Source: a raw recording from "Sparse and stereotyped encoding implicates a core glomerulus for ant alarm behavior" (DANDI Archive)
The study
The authors image odour-evoked calcium signals in the antennal lobe, the brain's first smell centre, of living clonal raider ants (Ooceraea biroi). They ask how alarm pheromones are represented across its glomeruli and how alike this is between individuals.

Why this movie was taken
It is one of many recordings, from the general odorant set (six ants), in which ants got general odorants, alarm pheromones or paraffin oil (negative control). Here a 60-day-old transgenic worker gets 48% ethanol from 2.3 to 7.3 s. Olfactory sensory neuron axons express GCaMP6s (brighter when calcium rises). Right antennal lobe, two-photon; up is lateral, right is anterior, though the picture may be rotated or mirrored. Left panel: fluorescence, dim planes brightened. Right panel: rise over the first two volumes, black 0% or less to white +150%; falls are not shown, and movement or depth drift can cause speckle, patches or bright edges. Each frame is a maximum projection of 8 of 33 planes (35-140 µm deep, 15 µm apart), so depths overlap. Sideways shifts were cancelled per plane; bleaching was not corrected. 40 volumes, about 1.2 s apart, 0 to 47.18 s; 0.385 µm per pixel, each panel about 148 µm wide.

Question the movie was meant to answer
Does fluorescence in the antennal lobe change around the ethanol stimulus, and if so where, when and for how long?

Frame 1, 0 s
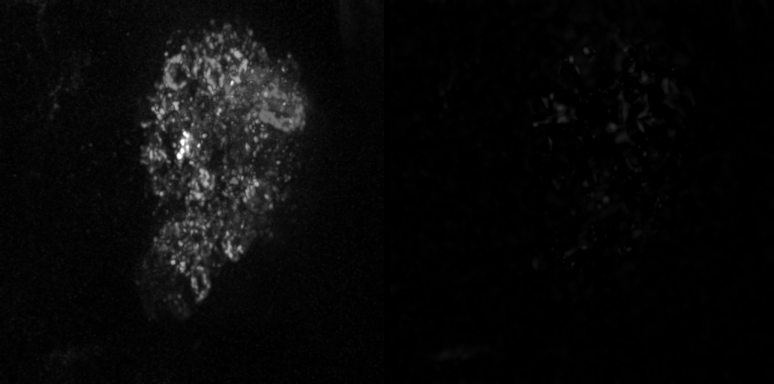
The olfactory sensory neurons of this worker's antenna send their axons into the right antennal lobe, where they end in many small glomeruli. In insects generally, axons of neurons carrying the same odorant receptor converge on one glomerulus and pass signals there to local interneurons and projection neurons. GCaMP6s is in the sensory axons, so the signal reports calcium entering the incoming terminals as they fire, not the output of the lobe. The ethanol puff at 2.3 s will test which glomeruli receive input, how strongly, and how long the calcium takes to clear.

The lobe is now at rest in clean air. Its axon terminals already glow as dense puncta, and several glomeruli appear as rings around a darker core, as expected if sensory axons end mainly in the glomerular rim, as described in other Hymenoptera. One especially bright cluster could reflect higher resting calcium, more GCaMP or denser axons; a single frame cannot tell these apart. The rise panel is almost empty. Its faint flecks probably come from noise, slight movement or spontaneous firing, because this volume is itself part of the baseline. No glomerulus shows a clear, whole-unit rise, so this is the resting state against which ethanol will be judged.

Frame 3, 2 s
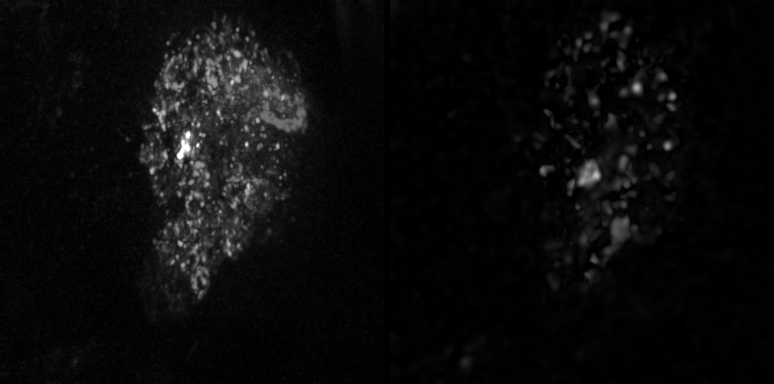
The ethanol puff has just begun, and fluorescence rises in scattered spots across the lobe, but this is not yet convincing evidence that sensory axons have responded. The volume covers roughly 2.4 to 3.6 s, so ethanol could already have opened receptor channels in the antenna and sent spikes into the terminals. Two patches are about the size of a glomerulus, one beside the brightest cluster and one farther along the lobe toward its narrow end, and they are the best candidates for real calcium entry.

Against this, the tissue seems to have moved in depth: the ring glomerulus near the broad end loses its clear outline, and the axon puncta rearrange and look different throughout the lobe. A small shift of the brain, perhaps from the animal moving, would bring other axons into focus and produce the same speckle. If the two patches reflect calcium, they should persist or grow while ethanol flows and then decay together.

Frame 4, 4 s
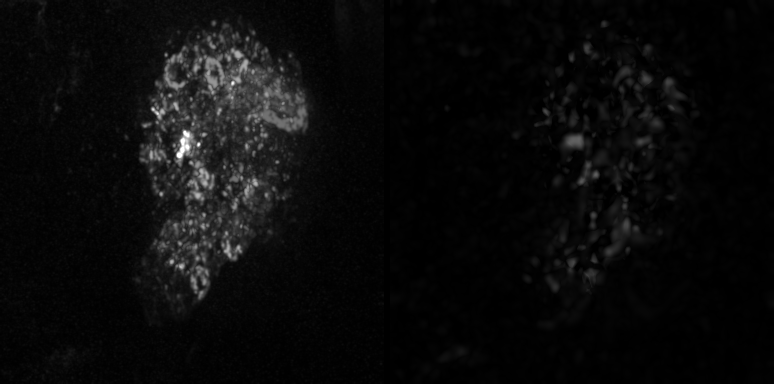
Ethanol is still flowing, yet the candidate responses are not building, so this volume gives no clear sign that the sensory axons are being driven in a sustained way. The patch beside the brightest cluster has shrunk to a few small spots, and the one toward the narrow end has faded to a weak haze. GCaMP6s usually takes about a second or more to dim after firing stops, so losing most of the signal by the next volume, with the odour still on, fits tissue movement better than calcium, although a brief burst of firing at odour onset is not excluded. The ring glomeruli near the broad end are sharply outlined again as the speckle weakens, suggesting that the lobe has moved back toward its resting depth.

One modest, compact rise now lies over the brightest cluster itself. Calcium may be entering those terminals, but a slight depth shift in such bright axons could produce the same change; it needs to persist through the next volumes.

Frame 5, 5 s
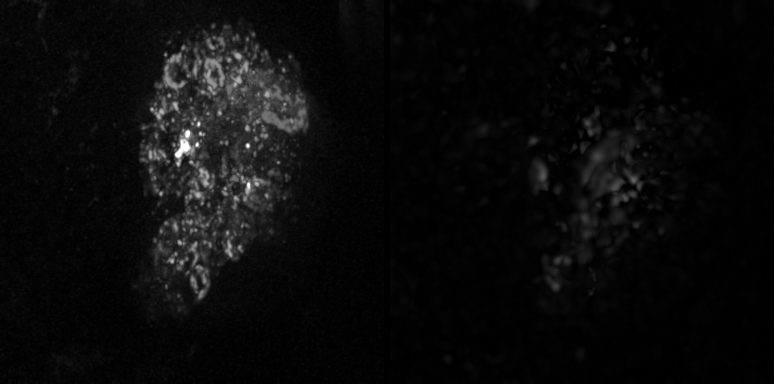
One small group of sensory terminals may now be responding, about 2.5 to 3.5 s into the puff. A small oval patch, about 9 by 4 µm and so glomerulus-sized, appears within one volume at the lobe margin near the brightest cluster, where there was no rise at 4 s. The glow of the tissue itself increases there by about a third, while the ring glomeruli near the broad end stay outlined as at rest. A new rise confined to one unit while its neighbours hold their shape is what calcium entering one glomerulus's axons would look like, but it must hold its place to count. The compact rise over the brightest cluster has vanished within one volume, quick for GCaMP6s while odour is still flowing, so it was more likely a small depth shift.

A weak, smooth haze has also spread across the dim core. It could be modest calcium entry into several deep, overlapping glomeruli, perhaps in slowly recruited axons. But its edge breaks into speckle, and new bright puncta have appeared nearby, as if other axons had come into focus. The broad-end rings show no clear rise, so any ethanol drive is not strong across the whole lobe.

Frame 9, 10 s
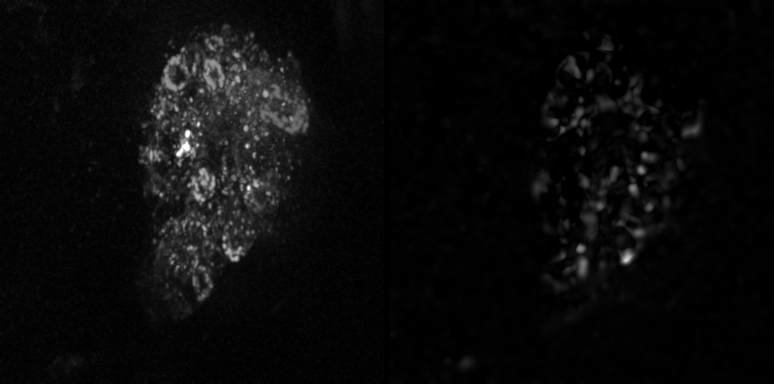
One small group of sensory terminals now gives a probable ethanol response. The oval patch at the lobe margin near the brightest cluster, about 13 by 6 µm and so glomerulus-sized, held its place. It averaged about a 37% rise at 6 s with odour still on, stayed up at about 25% to 8.5 s as the puff ended, and is down to about 15% at 10 s. Such a rise and smooth fall fits calcium entering one glomerulus's axons and then clearing. In another ethanol recording of this ant a patch at the matching margin brightened in the same volume and then faded, and a second ant given ethanol showed one in a similar place slightly later, so chance depth drift is a poor explanation.

The core haze also outlasted the puff as a curved band, so it was steadier than the speckle, but it kept changing shape and has now largely broken up; its origin remains unclear.

The newest rises are probably movement. About 2 s after odour offset, speckle covers the lobe while a ring glomerulus below the brightest cluster comes into focus and the large glomerulus at the opposite margin changes outline. The ring glomeruli near the broad end brighten along one side, as displaced edges would.

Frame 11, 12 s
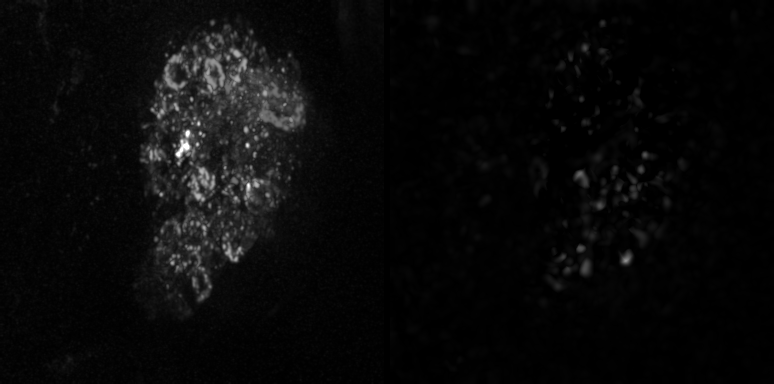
The probable ethanol response is fading away. The oval glomerulus-sized patch at the margin near the brightest cluster weakened again by 11 s and by 12 s is only a faint, hollow ring, at about a sixth of its peak. A decline lasting about 5 s after odour offset fits sensory terminals that have stopped firing and are clearing calcium, and the ring would suit axons ending mainly in the glomerular rim, where sensory axons were seen to enter glomeruli in hornets (PMC5469875). The decline ran on smoothly while the rest of the lobe was displaced and came back, so drift explains it less well than calcium does.

The speckle over the broad end, including the one-sided edges on its ring glomeruli, collapsed within two volumes, supporting the earlier reading of movement. Rises persist toward the narrow end, strongest on one side of a cup-shaped glomerulus at the margin, and a new one caps the ring glomerulus below the brightest cluster. These cover only parts of glomeruli, while neighbouring outlines sharpen or change, so the lobe has probably settled at a slightly different depth rather than received new input.

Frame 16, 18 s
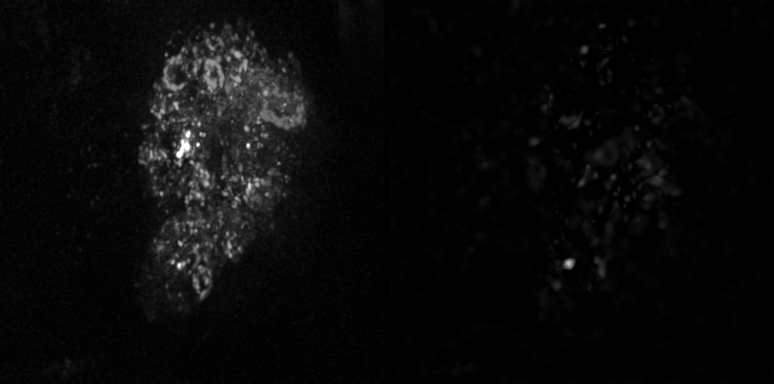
The sensory terminals show no new odour-locked response during these 6 s of clean air; most changes follow the depth of the lobe. The rises on the cup-shaped glomerulus and the cap on the ring glomerulus below the brightest cluster dim at 13 s, return in the same places at 15 to 16 s, then fade at 17 s as that ring loses its outline, the cup's being gone by 18 s. Calcium clearing from axons should not reverse in step like this across unrelated glomeruli, whereas a brain shifting between depths would do it.

The curved core band also returns with the speckle, about 8 s after odour offset, which weakens the idea that the earlier core haze was an ethanol response. The oval marginal patch is masked during the 15 to 16 s shift and faintly visible again at 18 s, never above about a sixth of its peak. It could be the tail of the response, with its brief loss due to the shift rather than to renewed firing.

A compact spot toward the narrow end, smaller than a glomerulus, appears at 17 s and persists at 18 s, when its fluorescence has about doubled. The ring glomeruli are close to their resting outlines at 18 s, so a gross depth shift does not explain it well. Spontaneous calcium entry in a few terminals and a local displacement of bright axons both remain possible.

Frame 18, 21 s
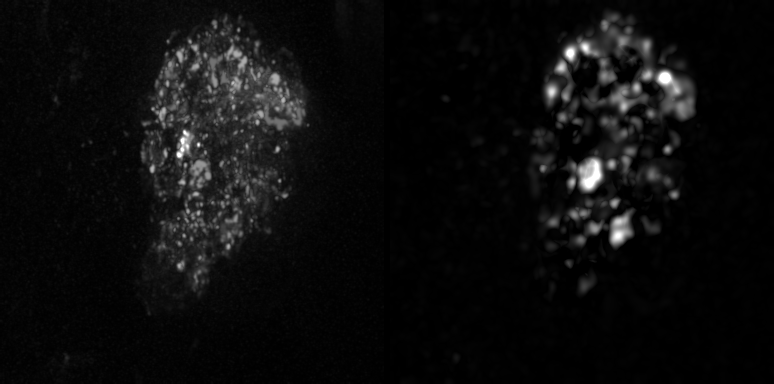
The lobe has probably jumped to another depth, about 13 s after ethanol ended, rather than received a new burst of sensory input. At 19 s the terminals were near rest: the compact spot toward the narrow end had gone, and only a weak partial rise lay on the ring glomerulus below the brightest cluster. By 21 s rises cover much of the lobe, the most widespread in this stretch. At the same time the ring glomeruli at the broad end and narrow tip lose their outlines, and dark gaps in the rise panel mark where broad-end rings had been. Firing would brighten rings in place rather than replace them with different puncta.

Two glomerulus-sized patches are strongest, on the ring glomerulus below the brightest cluster and near the cup-shaped glomerulus. They could include spontaneous calcium entry, but they seem to match the pair seen at odour onset; returning without odour, they weaken the case that the earlier pair was an ethanol response.

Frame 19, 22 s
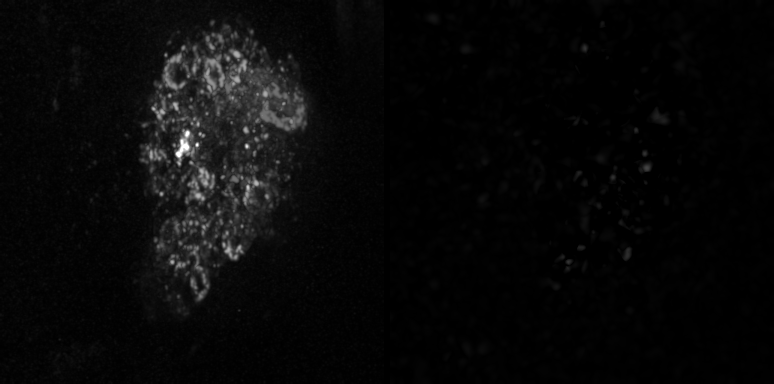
The lobe has returned close to its resting depth, and its sensory terminals show almost no excess calcium about 15 s after ethanol ended. Rises that covered much of the lobe at 21 s have nearly all vanished in one volume, including the strong pair on the ring glomerulus below the brightest cluster and near the cup-shaped glomerulus. At the same time the rings at the broad end and narrow tip, the cup-shaped glomerulus and the rim of the large glomerulus at the opposite margin regain their outlines.

Calcium bound to GCaMP6s would probably leave a fading tail in glomeruli that bright, whereas a brain slipping back to its earlier depth would clear every rise at once while restoring the anatomy. This strongly supports movement at 21 s, and further weakens the similar pair at odour onset. The oval marginal patch leaves at most a trace, so no clear ethanol response persists; the few remaining faint specks are smaller than glomeruli.

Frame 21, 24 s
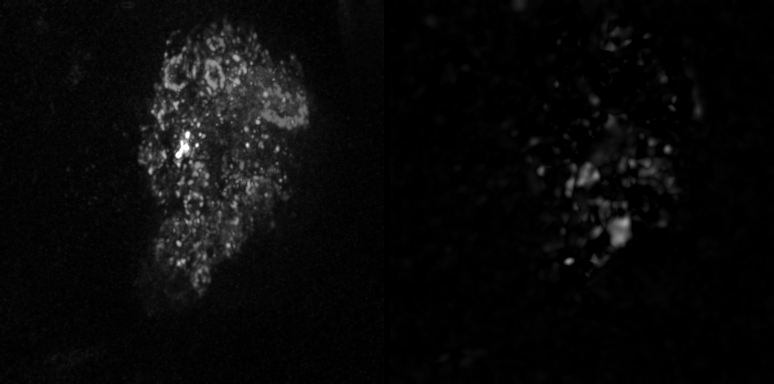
The lobe has probably shifted in depth again, about 17 s after ethanol ended, rather than received sensory input. The terminals were still near rest at 23 s, with only faint hazes and the ring and cup outlines intact. Within one volume, rises then fill the half of the lobe toward the narrow end, while the ring glomerulus below the brightest cluster, the cup-shaped glomerulus and the ring at the narrow tip lose their outlines. The broad-end rings stay recognisable with little rise, so the brain may have tilted, or moved less than at 21 s.

The same pair of glomerulus-sized patches is strongest, below the brightest cluster and beside the cup-shaped glomerulus. Spontaneous calcium entry could contribute, but firing should brighten those outlines in place, not replace them with other puncta. Because the pair recurs in clean air whenever the lobe shifts this way, its appearance at odour onset is poor evidence for an ethanol response.

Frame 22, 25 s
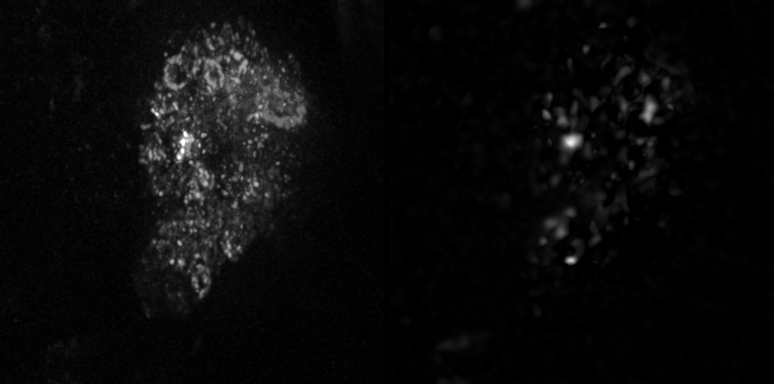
The lobe has probably moved again, this time through its resting depth and slightly past it, while its sensory terminals receive no clear input about 18 s after ethanol ended. The recurring pair of patches collapses within one volume, and the ring glomerulus below the brightest cluster, the cup-shaped glomerulus and the ring at the narrow tip regain their outlines, as they did at 22 s. That supports movement as the cause of the 24 s rises.

The excess now lies elsewhere: speckle toward the broad end, a patch at the inner edge of the large glomerulus, and a strong compact rise at the brightest cluster. Spontaneous calcium entry could explain the last, yet the cluster's peak fluorescence looks lower than at 24 s, as if its bright axons had slid into a neighbouring plane. Faint tissue outside the lobe also rises, which sensory firing would not explain. A similar rise at 4 s therefore looks even less like an ethanol response.

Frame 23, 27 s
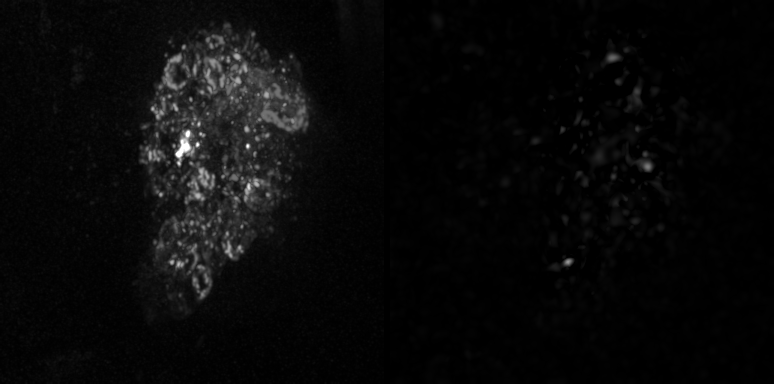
The lobe has settled back near its resting depth, and about 19 s after ethanol ended its sensory terminals show little excess calcium. The strong rise at the brightest cluster vanished within one volume, even though the cluster's own peak fluorescence is higher than at 25 s. Clearing calcium should dim those axons, so their return to their usual plane explains this better and supports reading the 25 s rise as displacement. The patch at the inner edge of the large glomerulus, most of the broad-end speckle and the faint rise outside the lobe fell together, while the ring glomeruli and the large glomerulus's rim sharpened.

A compact spot toward the narrow end is dimmer but stays in place across both volumes, and small new spots lie near the broad tip and below the large glomerulus. Spontaneous firing in a few axons could produce them, but they are smaller than glomeruli, so a slight residual depth offset is at least as likely.

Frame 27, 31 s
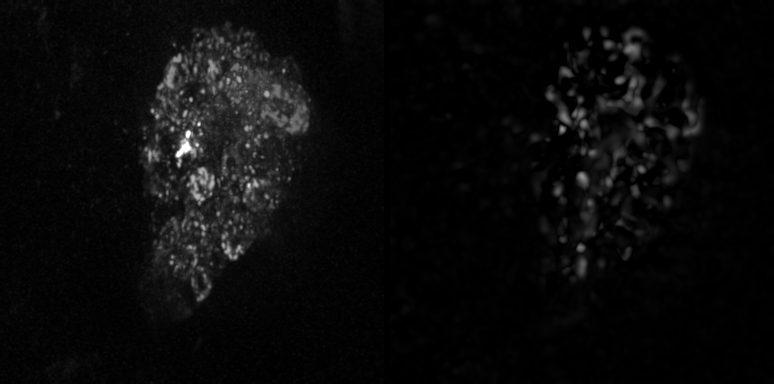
The lobe is probably being rocked both ways through its resting depth, while its sensory terminals show no convincing new input 20-24 s after ethanol ended. At 28 s the familiar pair of patches returned, below the brightest cluster and beside the cup-shaped glomerulus, while the broad-end rings stayed outlined. One volume later both had collapsed, and rises moved to the broad end and the outer rim of the large glomerulus. The terminals were near rest at 30 s, then the 29 s pattern returned more strongly at 31 s, now lobe-wide, as the broad-end rings blurred and the ring below the brightest cluster sharpened.

Two alternating patterns, each clearing within a volume, suit opposite displacements better than GCaMP6s decay; body movement or haemolymph pumping might drive them. The compact spot toward the narrow end flared at 28 s and vanished by 29 s, which favours focus over spontaneous firing. The 31 s speckle shares part of its pattern with that at 10 s, which gives the movement reading there limited support.

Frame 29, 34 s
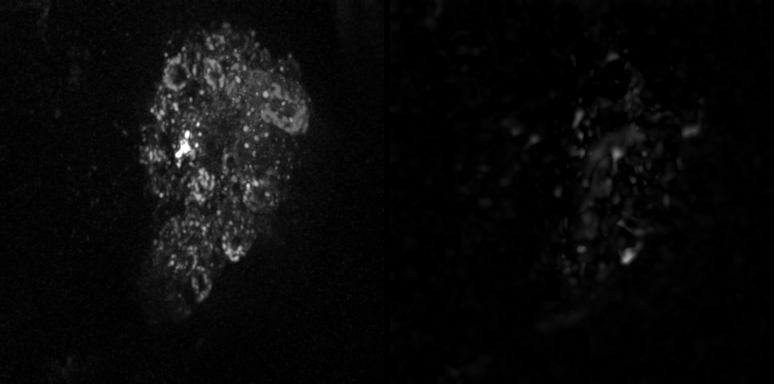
The lobe has held its displaced depth for one more volume and then slipped back toward rest, with no sign of lobe-wide sensory input about 26 s after ethanol ended. At 33 s the speckle was in the same places, slightly weaker, while the broad-end rings stayed blurred. By 34 s most of it had vanished as those rings and the rim of the large glomerulus sharpened, again coupling the rises to anatomy rather than to gradual GCaMP6s decay.

What remains is a smooth, curved haze through the dim core, with a small spot inside it that has kept its place since 31 s. Slow calcium changes in deep terminals could contribute, but in dim tissue even a small depth offset gives a large percentage rise. Because this band recurs long after the odour, the core haze near the puff is weaker evidence for an ethanol response. A patch on one edge of the cup-shaped glomerulus strengthened, covering only part of that unit, and so probably reflects residual displacement.

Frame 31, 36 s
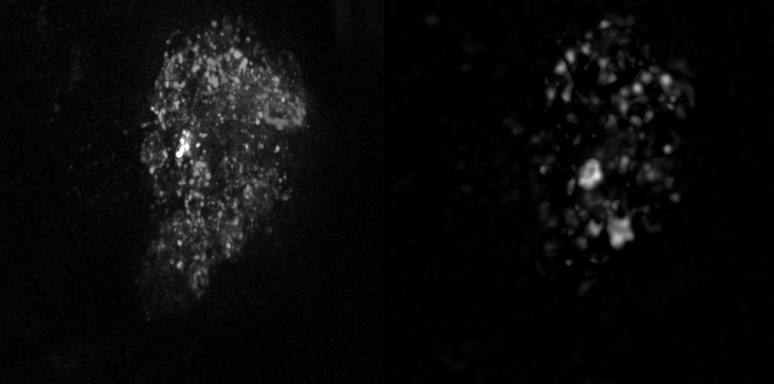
The lobe has probably jumped in depth again, about 28 s after ethanol ended, after a brief return toward rest. At 35 s the core haze had broken into small spots and the patch on the cup-shaped glomerulus had nearly gone, while the ring and cup outlines held. This supports residual displacement as the source of the haze and the cup patch. The small spot beside the dark core gap, present since 31 s, dimmed much less, so it may have a separate cause, such as calcium in a few axons.

By 36 s rises cover most of the lobe, and the familiar pair, below the brightest cluster and beside the cup-shaped glomerulus, is again strongest. The broad-end rings, the ring below the brightest cluster and the cup lose their outlines together, and the large glomerulus shows a smaller profile, much as at 21 s. The patch below the brightest cluster has a bright rim and dimmer centre, like a glomerulus innervated at its edge, so spontaneous input there is possible. Yet it recurs with the same loss of anatomy, which favours a neighbouring level of axons sliding into the imaged planes.

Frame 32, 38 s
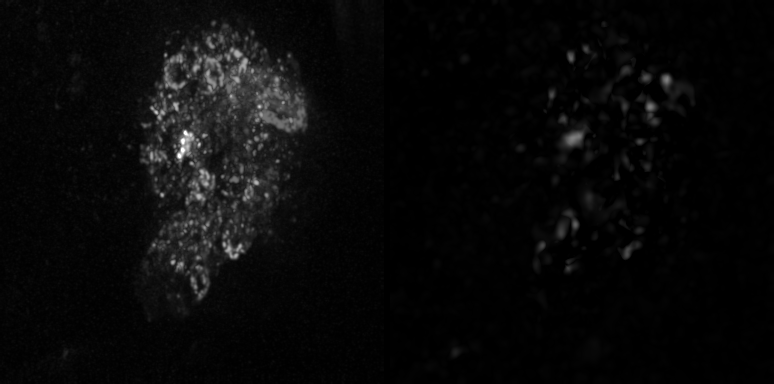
The lobe has probably swung back through its resting depth and slightly past it, about 30 s after ethanol ended, with no convincing new sensory input. Within one volume the pair of patches below the brightest cluster and beside the cup-shaped glomerulus collapses, too completely for GCaMP6s clearing from such strong rises. Meanwhile the broad-end rings, the cup and the narrow-tip ring regain their outlines, and the large glomerulus recovers its broader profile.

A compact rise replaces the pair at the brightest cluster, although the cluster's brightest axons look no brighter than at 36 s. Tissue outside the lobe, beyond the narrow end, also brightens faintly. The same sequence ran from 24 to 25 s, so this rise most likely comes from displaced bright axons, though spontaneous calcium entry cannot be excluded. A few small spots beside the large glomerulus outlast the shift; they are smaller than glomeruli, and sustained firing or a residual offset could explain them.

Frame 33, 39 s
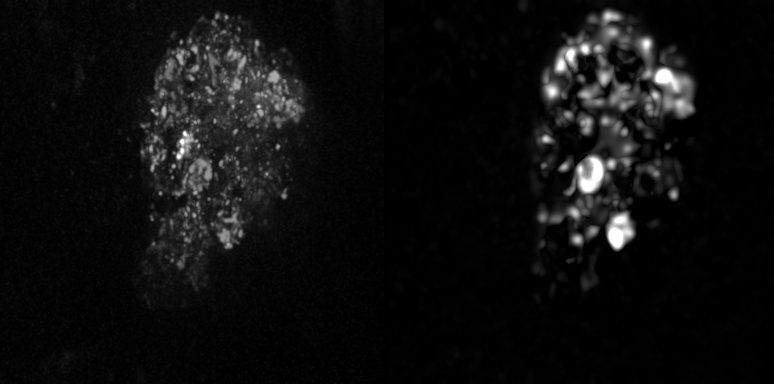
The lobe has probably been displaced in depth again, about 31 s after ethanol ended and farther from rest than at any earlier time, taking its sensory terminals to a level like that at 21 and 36 s and, toward the narrow end, at 24 s. Within one volume the broad-end rings break into scattered puncta, leaving dark gaps where their rims had been, while the cup and the narrow-tip ring lose their outlines. The familiar pair of patches is strongest. The one below the brightest cluster is a bright shell around a dimmer centre, as a glomerulus innervated mainly at its rim would look when a different section enters the planes.

The large glomerulus also rises strongly, but its smooth profile has become a clump of puncta, so different axons are probably in view. Spontaneous input to these glomeruli could add to the signal. However, the compact rise at the brightest cluster disappears as the others appear, supporting displacement as its cause at 38 s. The uneven spacing of these jumps suggests intermittent body movement, though sampling every 1.2 s could disguise a regular pulse.

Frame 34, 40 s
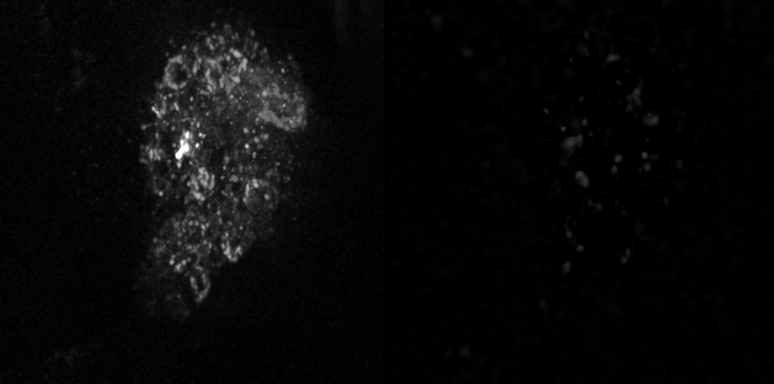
The lobe has slipped back to its resting depth, and its sensory terminals show almost no excess calcium about 33 s after ethanol ended. The saturated pair of rises, below the brightest cluster and at the cup-shaped glomerulus, falls close to baseline within one volume, as does the strong rise at the large glomerulus. Terminals full of calcium-bound GCaMP6s would probably still be glowing after 1.2 s, and unrelated glomeruli would be unlikely to clear so completely together. At the same time the broad-end rings, the cup, the narrow-tip ring and the large glomerulus's smooth rim all reappear, so the rises again left as the anatomy returned.

The weak spots that remain include one on the brightest cluster and one on part of the ring glomerulus below it. Low spontaneous firing could produce them, but they cover only parts of glomeruli, so a small residual offset is as likely. The oval marginal patch shows no clear rise, so nothing here suggests a lasting ethanol response.

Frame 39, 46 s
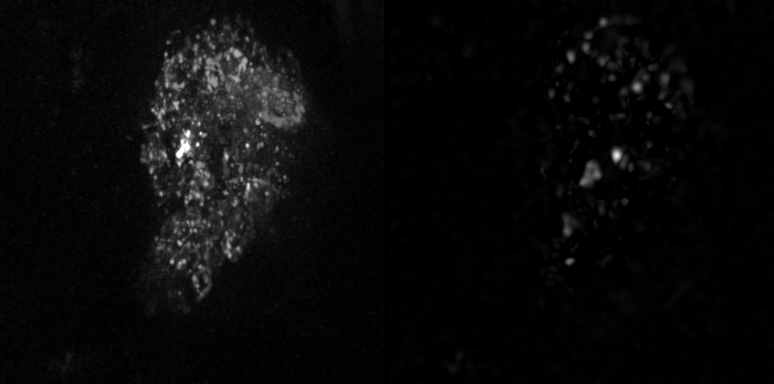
A few axons deep in the lobe may have been loaded with calcium for the last 5 s, the steadiest late signal in the movie. A compact rise, only about 5 by 4 µm, lies beside the dark gap in the core as a bright bead on a thin process. It is strong at 41 s, peaks at about 44 s, dips at 45 s and is strong again at 46 s. It is not new: the weaker spot that held from 31 to 35 s was in the same place, and it sank to a low level at 40 s. The present rise outlasts changes around it that fit depth shifts, and from 41 to 44 s the ring outlines stay near rest, so spontaneous firing in one or a few axons is possible. It is much smaller than a glomerulus and first stood out about 24 s after ethanol ended, so it is not a plausible odour response; a bright axon displaced at the gap's edge could also explain it.

The remaining rises probably reflect movement. Partial rises on the cup-shaped glomerulus at 45 s collapse by 46 s, when speckle covers the broad end as its rings blur and a patch returns on the ring glomerulus below the brightest cluster. The oval marginal patch stays the best ethanol candidate, with no renewed rise.

